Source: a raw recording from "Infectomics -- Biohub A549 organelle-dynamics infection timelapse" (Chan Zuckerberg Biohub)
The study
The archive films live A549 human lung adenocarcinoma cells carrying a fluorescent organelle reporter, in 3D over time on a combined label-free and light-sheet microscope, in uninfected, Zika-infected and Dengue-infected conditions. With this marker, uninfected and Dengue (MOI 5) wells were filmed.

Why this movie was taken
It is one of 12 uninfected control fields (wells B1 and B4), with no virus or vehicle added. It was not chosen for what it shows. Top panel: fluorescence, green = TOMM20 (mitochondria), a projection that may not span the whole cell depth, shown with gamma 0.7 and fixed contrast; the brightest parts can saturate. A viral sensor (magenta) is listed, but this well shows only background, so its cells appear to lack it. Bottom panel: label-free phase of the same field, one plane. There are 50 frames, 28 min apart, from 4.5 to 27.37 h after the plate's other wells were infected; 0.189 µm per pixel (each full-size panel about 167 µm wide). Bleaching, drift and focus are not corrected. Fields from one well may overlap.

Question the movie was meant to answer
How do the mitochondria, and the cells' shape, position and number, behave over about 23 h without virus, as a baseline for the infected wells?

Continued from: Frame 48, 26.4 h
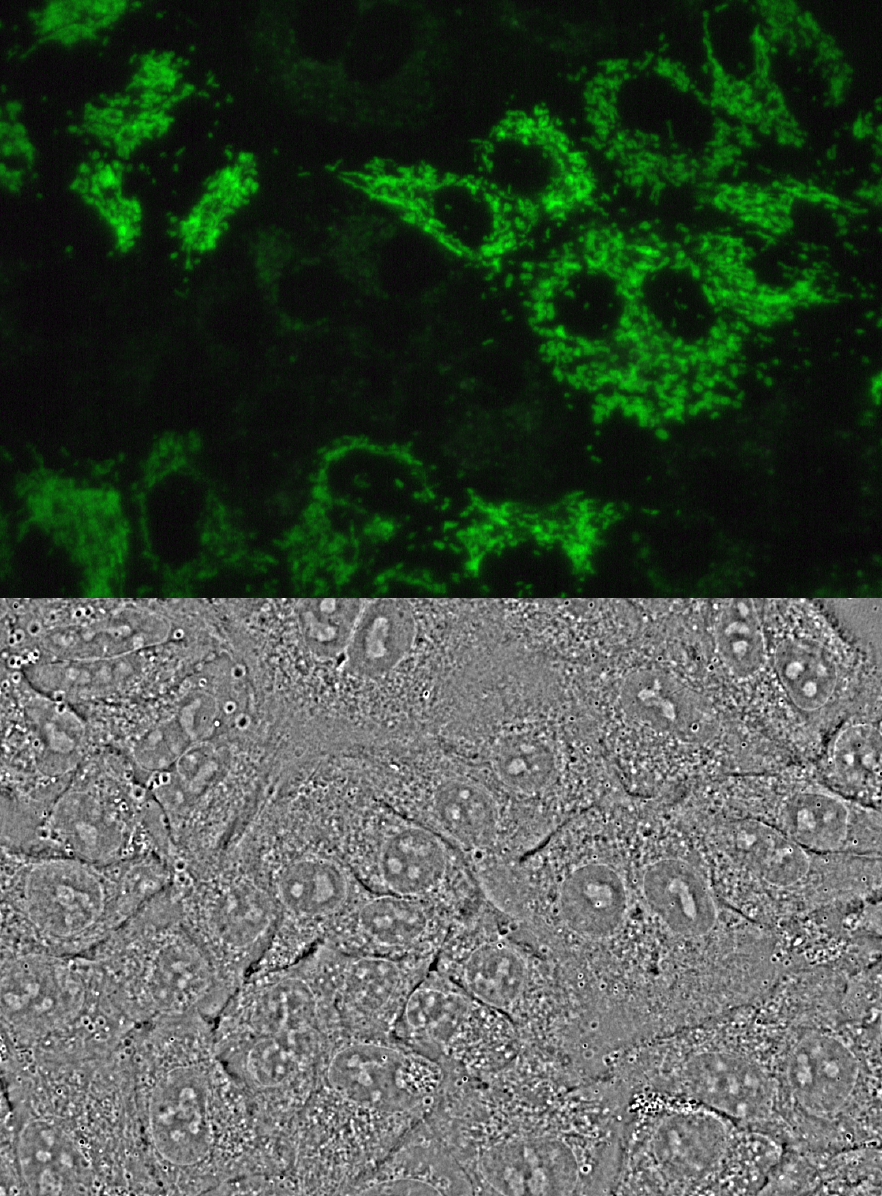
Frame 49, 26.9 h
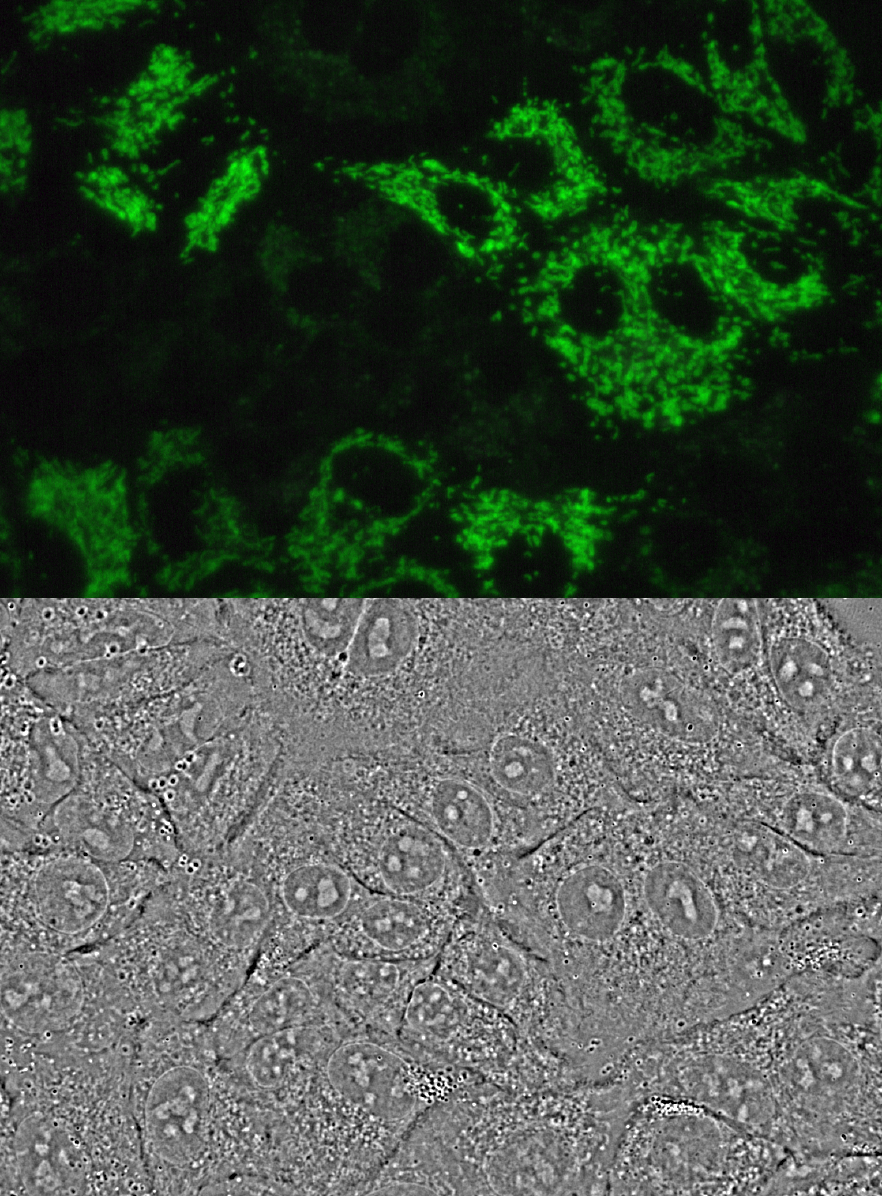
The sheet stays in interphase, with no cell rounding and nucleoli intact, while individual cells reshape their mitochondrial networks within half an hour. The cell with the lower arch extends it down the open side, so a thin band now nearly encloses its nucleus and leaves the cluster of refractile vesicles largely outside. Microtubule transport probably supplies that band, although a small nuclear or focal shift could bring existing mitochondria into view.

The upper of the fifth division's daughters does the reverse: its ring opens toward the smooth lamella and leaves a crescent on the far side, while its sister keeps its ring. Perinuclear rings and crescents therefore look like interchangeable states rather than stages of a fixed sequence.

The binucleate cell still carries mostly short rods, so its fragmentation persists, yet its bridge, spread and both nuclei are preserved, which favours tolerated remodelling over decline. At the left, one recent daughter's lower cluster turns obliquely, while its neighbours show a few longer threads among mostly short rods, too slight a change to tell fusion from flattening.

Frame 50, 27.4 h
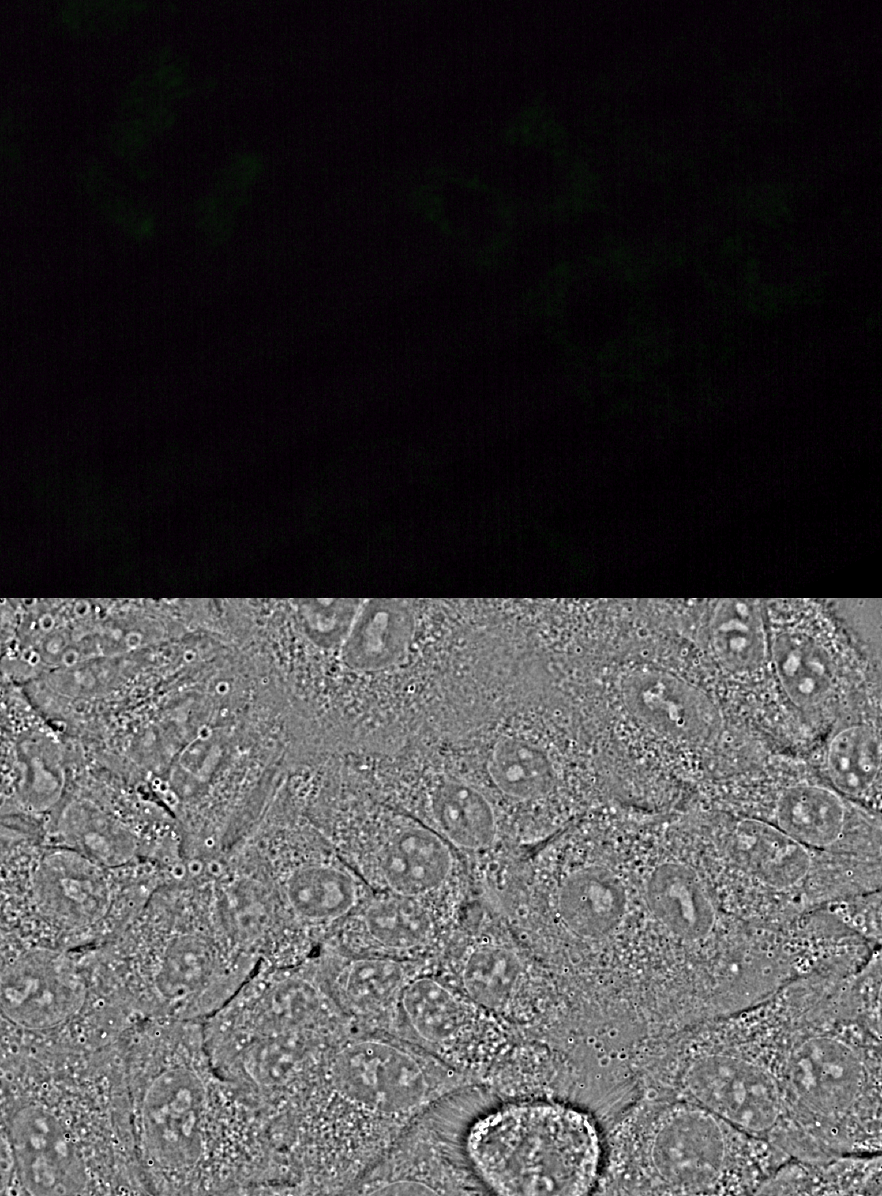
The sheet is still cycling as the movie ends: the TOMM20-positive cell with the mitochondrial arch, below the binucleate cell, rounds up within one interval. Flat at 26.9 h, it is now a thick, bright-rimmed dome whose radial retraction fibres still tether it to the substrate. Rising cortical tension at mitotic entry is the likely cause, as in earlier divisions. Its chromosomes cannot be identified and no split follows, so retraction from stress remains possible.

Neighbouring cells stay flat with nucleoli, and the binucleate cell keeps both nuclei undivided. TOMM20 signal drops to a few percent of its level half an hour earlier in every cell at once, leaving a faint haze in the former mitochondrial pattern. Other fields of this well go dark at the same moment while fields in other wells keep their signal, and the cells here are intact. This is therefore failed illumination or detection, not mitochondrial loss, and it hides whether the rounded cell's network fragments.

As a baseline, these uninfected cells keep dividing, fill their gaps and reversibly remodel mitochondria, with no clear death in this field.

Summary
These uninfected A549 cells form a growing epithelial-like sheet in which division, spreading and mitochondrial remodelling are coupled. The TOMM20 networks wrap interphase nuclei as rings, crescents or threads, probably arranged along microtubules. Eight TOMM20-positive cells divide in full view between 5.9 and 23.6 h, and a ninth almost certainly does at the field's edge by 8.7 h. Cells usually go from flat to rounded or already split within about an hour, and the better-resolved ones break their networks into short, dispersed pieces. Every visible TOMM20-positive daughter pair receives mitochondria, then flattens and regains a perinuclear network, often with longer threads. This fits mitotic fission followed by fusion, known from other cells [PMC8595210], although shape changes also affect what can be resolved.

At least seven reporter-dark cells also divide, at 8.7–11.5 h and 21.8–23.2 h. Spreading cells shrink the bare gap from about 1,300 µm² at 4.5 h to 340 at 11.0 h and under 50 by 12.9 h. At 27.4 h one more cell rounds, unresolved, while TOMM20 signal is lost in intact cells here and in other fields of the same well, an imaging failure.

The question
Partly answered. Shape and position are clear: cells stay spread, round up briefly to divide, and fill the gap (4.5, 11.0 and 16.6 h). Granular, retracted edge cells with coarse mitochondria can recover: one spreads and later divides (4.5–23.6 h). Number rises through at least 15 visible divisions with no clear death, and nuclei are visibly denser by 24.1 h. However, cells cross the field's edges, so this is not a growth rate. Mitochondria remain perinuclear and remodel reversibly, with shorter elements late on (24.1 and 26.4 h). The 27.4 h fluorescence is unusable. Changing focus, cell height and reporter expression limit measurement of fission, fusion or mitochondrial amount, and TOMM20 does not report function. One field cannot show what is virus-specific.

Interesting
1. Two cells hold two nuclei throughout and neither divides over 23 h, although their neighbours do: the bright one, probably binucleate (fairly sure), given its continuous mitochondrial bridge, and a reporter-dim one at the top whose nuclei stay pressed together (less sure, because a line separates them). A549 cells have wild-type p53 [PMC6835885], so a p53–p21 arrest is possible, but other work argues that binucleation alone does not stop the cycle [PMC554097], and one missed cycle is weak evidence. Test with membrane and DNA labels, a FUCCI cell-cycle reporter and p21 staining.

2. The bright binucleate cell's long threads at 16.6 h are short rods by 24.1 h, some apparently hollow. Traced mitochondria also become shorter on average late in filming in other uninfected fields, so this may be a shared effect of time, crowding or light (moderately sure of the change, unsure of the cause, as denser networks and imaging changes also affect tracing). Any virus effect must be compared with it. Compare lower light doses and plating densities, and block Drp1.

3. Neighbouring cells divide close together in time, as at 16.6–17.1 h and 21.8–23.2 h. Shared ancestry or local mechanical cues could synchronise them, but chance is plausible (low confidence). Track lineages across many fields and compare with shuffled division times.

